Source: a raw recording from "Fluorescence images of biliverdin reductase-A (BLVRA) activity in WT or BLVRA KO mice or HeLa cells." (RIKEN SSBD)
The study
SV40 large T-immortalised mouse embryonic fibroblasts, wild-type or Blvra-/-, express NIR-GECO1-P2A-EGFP and are filmed before and after 1 µM ionomycin, a calcium ionophore, in two independent experiments. NIR-GECO1 needs biliverdin as chromophore; biliverdin reductase-A converts biliverdin to bilirubin.

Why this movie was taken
It is one Blvra-/- recording of a set with wild-type controls given the same drug; N1 in the name probably means the first experiment. Left, grey: NIR-GECO1 (635 nm excitation), an inverse indicator, dimmer when calcium rises; weak signal may include autofluorescence. Right, green: free EGFP (488 nm), an expression reference, same field. Confocal, one plane, 20x, 1.242 µm/pixel; 30 unevenly spaced frames, 0 to 902 s. Addition time is not recorded; it is inferred between frames 3 and 4 (41-73 s), where the raw field jumped 16 µm, and focus may have shifted. The jump was removed by translation and cropping; light smoothing, fixed contrast per channel, gamma 0.7, no bleach correction. Brightness cannot be compared between panels or movies; the brightest EGFP pixels saturate.

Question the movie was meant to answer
In cells lacking biliverdin reductase-A, how does NIR-GECO1 signal behave before and after ionomycin, relative to EGFP?

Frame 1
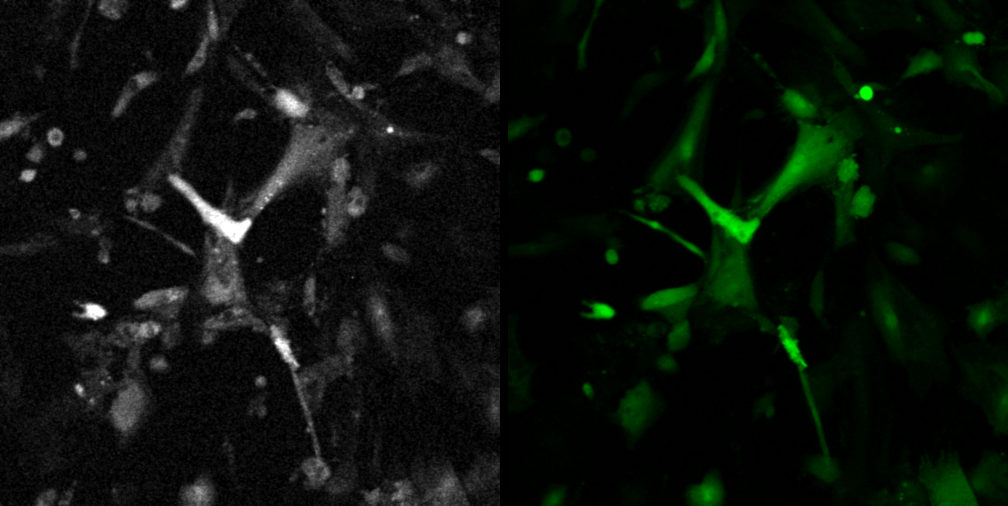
These Blvra-/- fibroblasts are at rest before the drug, and many already carry working calcium sensor. Heme oxygenase normally opens heme into biliverdin, which BLVRA reduces to bilirubin. Without BLVRA, biliverdin should persist, leaving more chromophore for NIR-GECO1; this frame alone cannot show that, because it contains no wild-type cells. The P2A sequence yields sensor and free EGFP from one transcript, so EGFP reports expression whether or not biliverdin is bound. Resting fibroblasts hold cytosolic calcium near 100 nM by pumping it out and into the ER. Ionomycin should carry calcium down those gradients, dimming NIR-GECO1 while EGFP stays comparatively steady.

The broad, spread cells and the intensely labelled V-shaped cell at the centre show signal in both channels, as expected of chromophore-loaded sensor at low calcium. The match is uneven: the thin process beside the V-shaped cell has strong EGFP but faint near-infrared signal, while several small rounded cells show the reverse. Chromophore loading, resting calcium or autofluorescence could each explain this. The culture is also mixed in health: spread, adherent fibroblasts lie among rounded, lobulated cells that are probably blebbing or dying and may respond poorly.

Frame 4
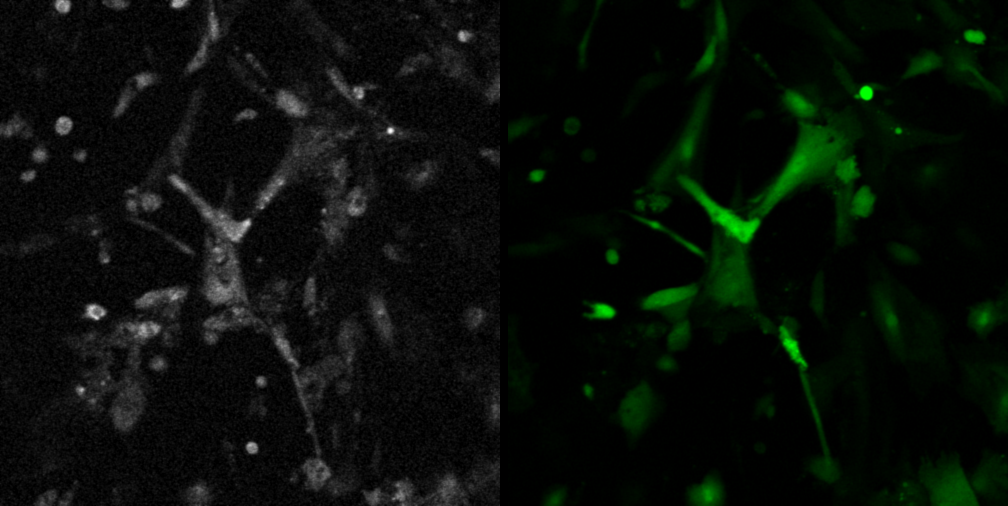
Calcium has probably flooded the cytosol of the responsive fibroblasts, as expected when ionomycin carries it in from the medium and out of the ER, which in turn opens store-operated channels. NIR-GECO1 holds steady through three frames, then drops in one step between the frames labelled 62 and 93 s (recorded at 41 and 73 s), the interval in which the drug was probably added. The V-shaped cell and the beaded spindle below it keep about a third of their signal and the broad cell about two fifths, while their EGFP dims by only about a tenth. Nearly every cell shares that small EGFP dip, so focus probably shifted slightly, but far too little to explain the sensor's fall. The flat baseline argues against simple bleaching.

The response is uneven. The spread cell beneath the V and several lobulated cells lose only about a fifth, part of it the shared dip, perhaps because autofluorescence dominates, their sensor was already calcium-bound, or their calcium rose little. Granules in the broad cell's process outlast its diffuse signal, so they are probably autofluorescent or hold unresponsive sensor. Some round bodies shift or newly appear, probably loose dead cells moved by the added fluid.

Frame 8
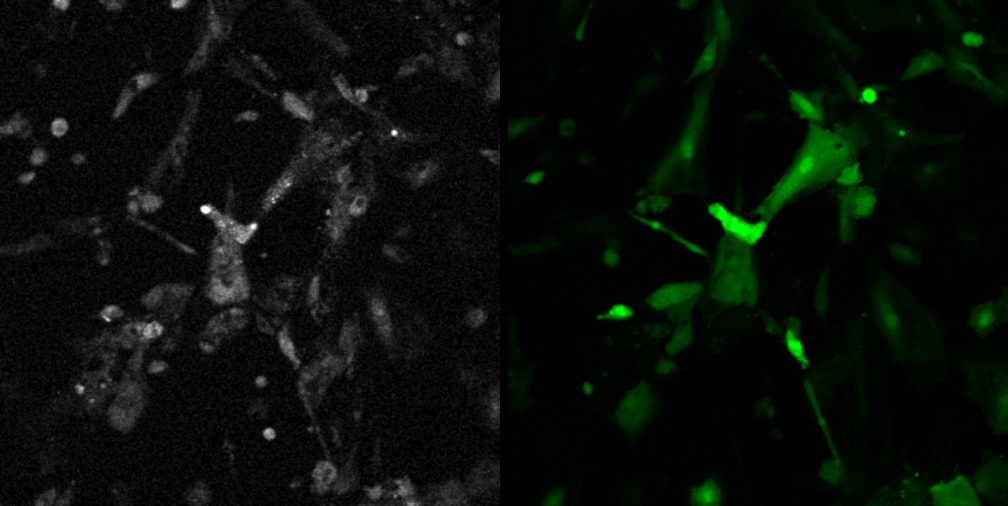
The cytosol probably stays calcium-loaded, and the fibroblasts now contract. NIR-GECO1 shows no general recovery, and a lens-shaped cell left of the spread cell beneath the V reaches its low only at 124 s, so calcium did not rise in every cell at once. The V-shaped cell draws in its long arm, slowly at first and then abruptly, its tip moving 28 µm between 187 and 218 s, as if its last adhesions gave way. The spread cell beneath it narrows, and the serrated cell at the field's margin pulls in its frilled edge, leaving beads. The spindle's body compacts and by 187 to 218 s a dark gap opens between it and its long process, so the two have parted or the process belongs to another cell. The broad cell's far margin turns ragged, with probable retraction fibres or small blebs.

In other cells, calcium–calmodulin activates myosin light-chain kinase, so myosin II pulls on actin, while calpain can cleave adhesion proteins such as talin [PMC3319578]. Both could act here, though neither is labelled.

In the V-shaped cell, EGFP and NIR-GECO1 both brighten by about a third or more as the arm shortens, NIR-GECO1 most at the retracting tip. The cytoplasm is therefore probably thickening within the optical section, and the brighter sensor need not mean falling calcium. Several spread cells barely change shape, so contraction is as uneven as the sensor response.

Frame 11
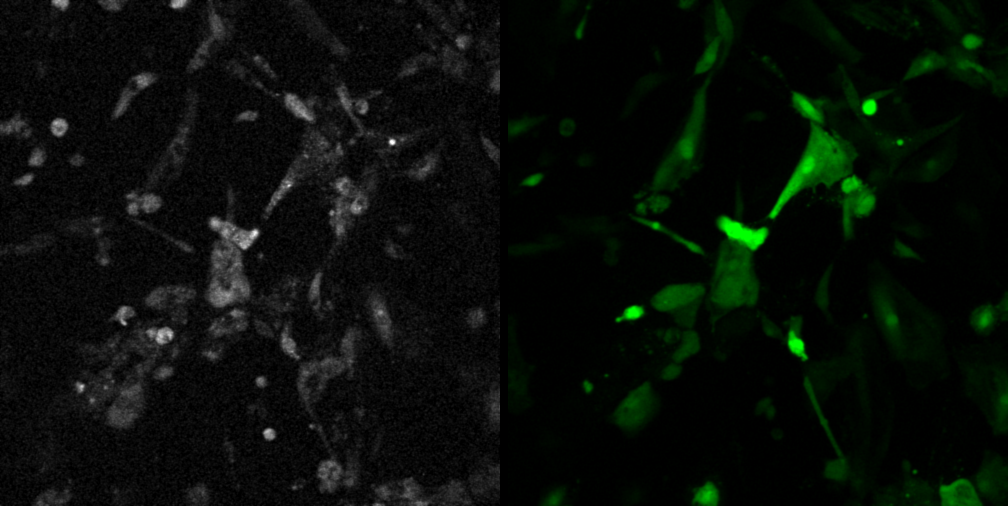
The fibroblasts keep retracting, and the weakest parts are now their thin edges rather than their bodies. The spread cell above and to the left of the V-shaped cell pulls in the sheet that reached toward the V's arm. Most of it withdraws by 249 s, leaving fine strands and then a beaded edge. The broad cell's process tapers to a point, and its opposite margin becomes scalloped, with small EGFP-positive specks just beyond it, probably broken retraction fibres or shed cytoplasm. Scallops fit membrane pulled taut between surviving adhesions. The V-shaped cell shortens by roughly another 15 µm by 280 s, about half of what it lost in the preceding interval, and then holds its length, as if little anchored length remains.

NIR-GECO1 still shows no general recovery, so pumps have probably not cleared the calcium. The V's tip dims and spreads from its 218 s peak while its EGFP stays strong, so that peak was brief and local. Retained EGFP argues against widespread membrane rupture. A modest focus shift could explain why faint flat cells sharpen as one rounded EGFP-positive body fades.

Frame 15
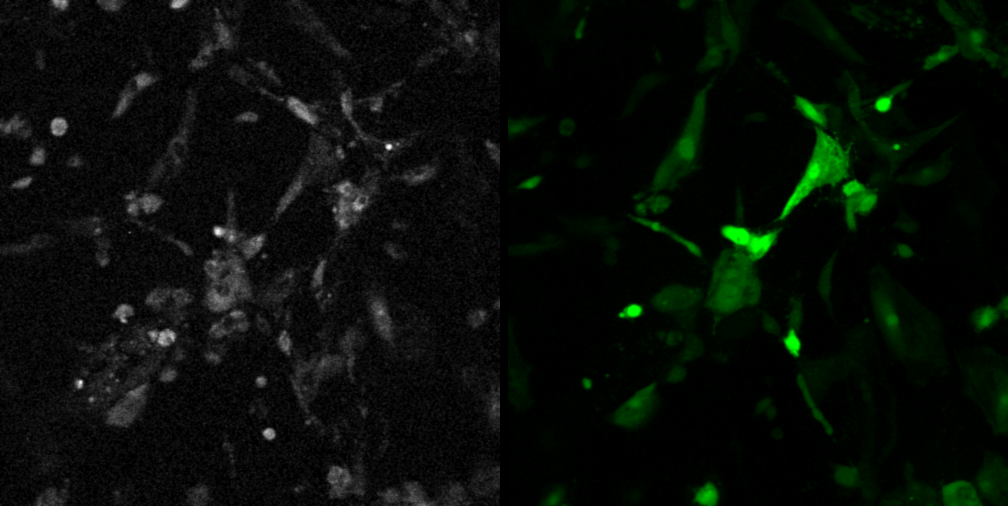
The contracting fibroblasts now tear away from remaining anchors, probably because sustained calcium keeps myosin tension high while adhesions weaken, and the first cells begin to lose EGFP. The broad cell's outer sheet draws in steadily, leaving spikes and beaded threads that are probably retraction fibres still stuck to the dish. The spindle's long process, already parted from its body, reaches a neighbouring cell until 373 s; by 404 s its far end has sprung back, leaving a beaded thread, as if a last adhesion let go. The V-shaped cell reshapes between 342 and 373 s into a compact lobe and a lobe fanning toward the broad cell's tip, perhaps pulled along a strand joining them.

NIR-GECO1 in the V fades further while its EGFP stays strong (though saturated), except that its tip condenses into a bright spot. Higher calcium or gradual bleaching could explain the fading; packed autofluorescent or unresponsive material could explain the spot.

The lens-shaped, flatter cell beside the square cell (the spread cell beneath the V) loses about half its EGFP while its near-infrared signal stays level. Free EGFP is probably leaking through a damaged membrane, since defocus should dim both signals. The serrated cell's EGFP also falls by about a third. This qualifies the earlier case for intact membranes.

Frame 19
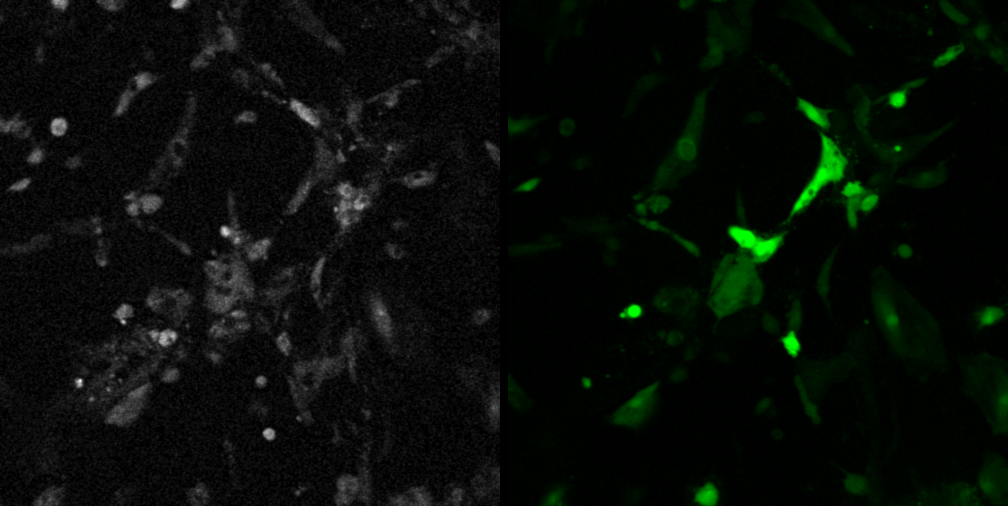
The fibroblasts keep contracting, and their cytoplasm gathers into thicker bodies as thin regions detach, while EGFP drains from more cells. The broad cell's sheet narrows throughout, leaving beads that are probably remnants of retraction fibres. Its pointed process keeps close to the V-shaped cell until about 529 s, then draws back by 560 s, leaving a beaded trail. The spindle's detached process also shortens and loses about a third of its EGFP, while the spindle's body keeps its own.

EGFP and NIR-GECO1 both look more concentrated in the broad cell by 560 s. Thickening probably explains this, so it need not mean falling calcium; other cells show no general recovery. Dark round spaces become clearer in its cytoplasm, perhaps vacuoles or swollen organelles excluding EGFP.

The elongated cell to the upper left of the V loses about half its EGFP, and its filled nucleus becomes a rim, while its near-infrared signal stays level. The serrated cell loses most of its EGFP faster still, and its weak near-infrared signal falls too. Leakage through damaged membranes fits both, with the larger or bound sensor usually lost more slowly, and level near-infrared signal argues against defocus in the elongated cell. Damage is not directly reported, and its timing varies between cells.

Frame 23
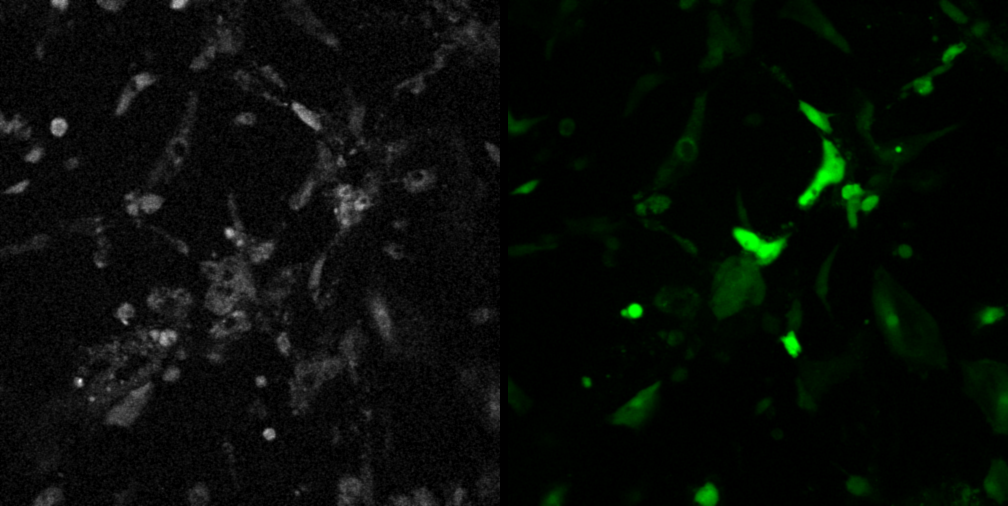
The fibroblasts keep releasing anchors, and loss of EGFP spreads, in one cell almost at a stroke. A small flat cell beside the rounded cluster next to the broad cell loses about three quarters of its EGFP between 622 and 684 s, most of it in the last interval, while its near-infrared signal, with a dark nuclear space, does not change. Defocus or bleaching would not empty one label so fast and spare the other, so its plasma membrane probably ruptured.

The broad cell's pointed process pulls back mainly before 622 s and then holds as a blunt end, with beads left near the nearly still V-shaped cell. The small rounded body above and to its right jumps about 25 µm along its process by 591 s, then creeps, trailing beads. A quick jump followed by slow movement fits elastic recoil after an adhesion fails better than crawling. Its EGFP meanwhile falls by about half and turns patchy.

The square cell beneath the V loses over a third of its EGFP while keeping its outline and patchy near-infrared signal. The spindle's detached process fades as well, but the spindle's body does not, so they no longer share cytoplasm. The large flat cell keeps all its EGFP, so uniform bleaching is unlikely. Remaining near-infrared signal may be retained sensor or autofluorescence; it shows no general recovery.

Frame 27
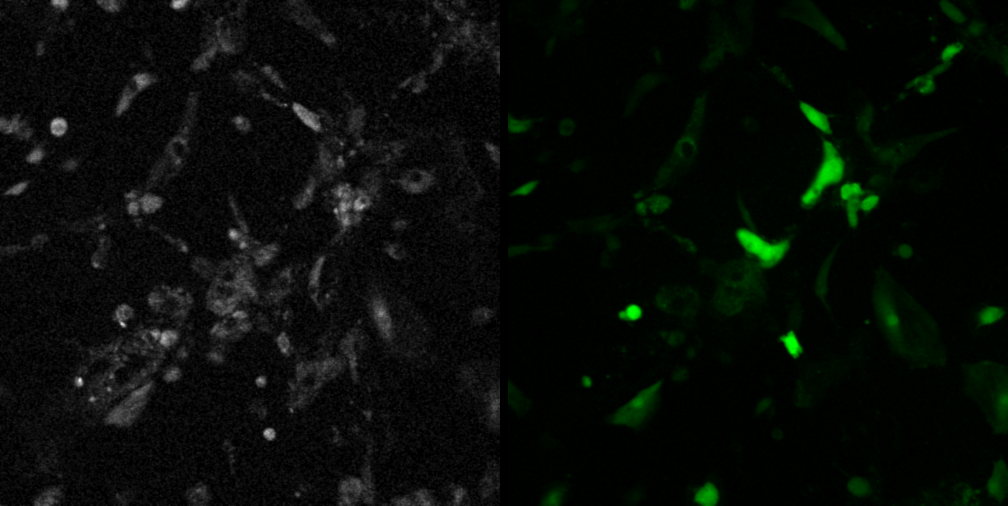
Contraction has nearly stalled, while loss of EGFP now reaches the brightest cells. The V and the broad cell barely move, probably because most of their stretched, weakly anchored length has already drawn in. Yet their EGFP falls by about a fifth and a quarter, without spreading into a larger area, while the spindle's body and the large flat cell hold theirs. The broad cell's near-infrared signal does not change. Slow leakage fits this better than bleaching or defocus, and the V's earlier saturation may have hidden its start.

The square cell beneath the V loses more than half of its remaining EGFP, clearly by 746 s, until only a mottled ghost with dark, probably nuclear, spaces remains. Soluble EGFP passes through nuclear pores, so a leaky plasma membrane would empty nucleus and cytoplasm together. The cell keeps its outline and most of its near-infrared signal, which may be retained sensor or autofluorescence. EGFP is therefore no longer a safe reference in these cells: a higher NIR-GECO1/EGFP ratio would not mean falling calcium.

A bright EGFP spot on the faint winged cell disappears between 778 and 809 s, perhaps a fragment detaching or a bleb bursting. NIR-GECO1 still shows no general recovery.

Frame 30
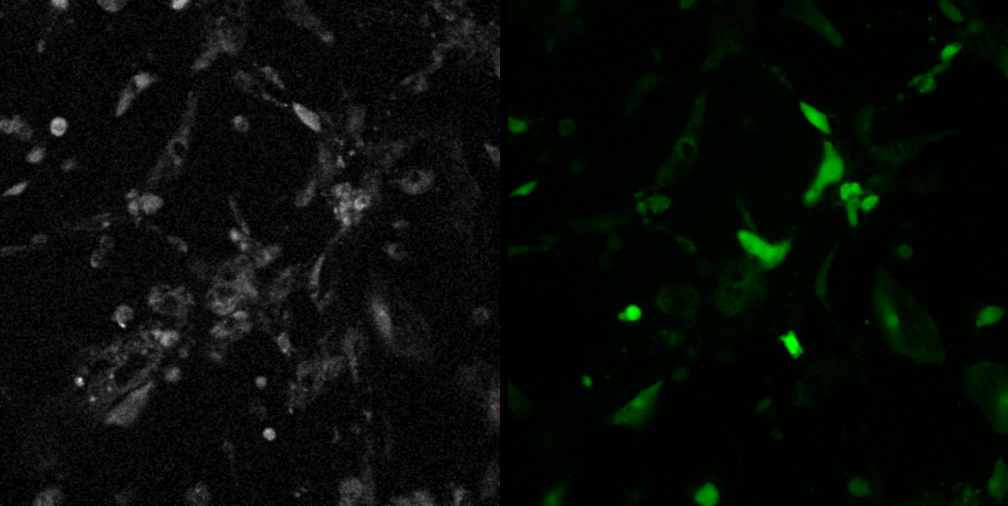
The fibroblasts have nearly stopped changing shape, and sensor signal stays low, so the responsive cells probably end the recording still loaded with calcium. The V-shaped cell, the broad cell and the rounded cluster beside it hold their positions, which suggests that tension now balances the few remaining anchors.

EGFP keeps slipping away, from bright cells as well as faint ones. The V and the broad cell each lose about another quarter and stand roughly 40% below their level at 684 s. The square cell loses a little more, and the winged cell beside the broad cell and a flat cell farther below also dim gradually, while near-infrared signal persists in places. The large flat cell and the spindle's body lose essentially none, so bleaching cannot explain it and leakage at different rates in different cells remains the likeliest cause.

In these Blvra-/- cells, then, NIR-GECO1 drops after the inferred ionomycin addition without general recovery, while EGFP is steady early but later unreliable in many cells, including the brightest. Wild-type cells given the same drug also dim, contract and lose EGFP, so none of this needs the loss of BLVRA.

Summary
These Blvra-/- fibroblasts already carry sensor at 0 s, probably loaded with biliverdin that they cannot reduce to bilirubin. Free EGFP, made from the same transcript, reports expression. NIR-GECO1 is steady for three frames and drops in one step between the frames labelled 62 and 93 s (recorded at 41 and 73 s; labels assume even spacing and run up to 23 s late). The V-shaped cell and the spindle keep about a third of their signal and the broad cell two fifths, while EGFP dips by about a tenth. Ionomycin has probably flooded their cytosol with calcium, and no general recovery follows.

Contraction comes next, probably driven by calcium-activated myosin II as adhesions weaken. The V's arm snaps in by 28 µm between 187 and 218 s, as the spindle's body parts from its long process. Thin sheets withdraw by 249 s, that process lets go at its far end by 404 s, and the broad cell's process pulls back by 560 s. Movement has nearly stalled by 809 s.

From about 340 s EGFP drains from one cell after another, usually while near-infrared signal stays. One small flat cell empties almost within one interval by 684 s, the square cell is a ghost by 809 s, and even the V and the broad cell lose roughly 40% between 684 and 902 s. Membrane leakage is likely but not directly reported.

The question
Partly answered. NIR-GECO1 is stable before ionomycin, falls by the frame labelled 93 s in the responsive cells while EGFP nearly holds, and shows no general recovery through 902 s. The paired channels on either side of the drop are the clearest evidence for a calcium response. Some cells barely respond.

Later frames are weaker evidence. Contraction thickens cells, the V's EGFP saturates, many cells lose EGFP, and bleaching and focus drift are uncorrected; NIR-GECO sensors bleach about four times faster than miRFP720 [PMC7723245]. A late NIR-GECO1/EGFP ratio could mislead. The addition time is inferred, and in another Blvra-/- recording the sensor falls only about a minute after the field jump, so the jump is not a sure mark of drug arrival. There is no vehicle control.

Two wild-type recordings also dim, and the typical NIR-GECO1/EGFP ratio settles near 0.5 to 0.7 of baseline in both genotypes, so these few fields show no clear difference in relative response. Whether losing BLVRA raises brightness cannot be judged, because display scaling differs between movies.

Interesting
First, EGFP leaves selected cells while near-infrared signal usually stays, at very different speeds: within about a minute in the small flat cell, over minutes in the square cell, and not at all in the large flat cell. Wild-type cells also become EGFP ghosts, so this is probably ionomycin or imaging stress rather than loss of BLVRA. Calcium overload may permeabilise membranes, releasing small EGFP before larger or bound sensor. Fairly sure of leakage, less of its cause; test with a membrane-impermeant DNA dye, z-stacks, calcium-free medium and a vehicle control.

Second, the V's retracting tip peaks in NIR-GECO1 at 218 s, dims, then condenses by 373 s into a bright spot that lasts, slowly fading, to the end. Thickened cytoplasm could explain it, as could locally lower calcium or packed autofluorescent material. Low confidence, because EGFP there is partly saturated; test with unsaturated volume imaging and a second calcium indicator.

Third, the cell beneath the V and several lobulated cells lose only about a fifth of their signal at the drop, and their near-infrared signal looks granular later. It may be autofluorescence, unresponsive sensor or already high calcium. The uneven response is fairly certain, its cause is not. Test with untransfected Blvra-/- cells, calcium chelation followed by saturating calcium, and added biliverdin.

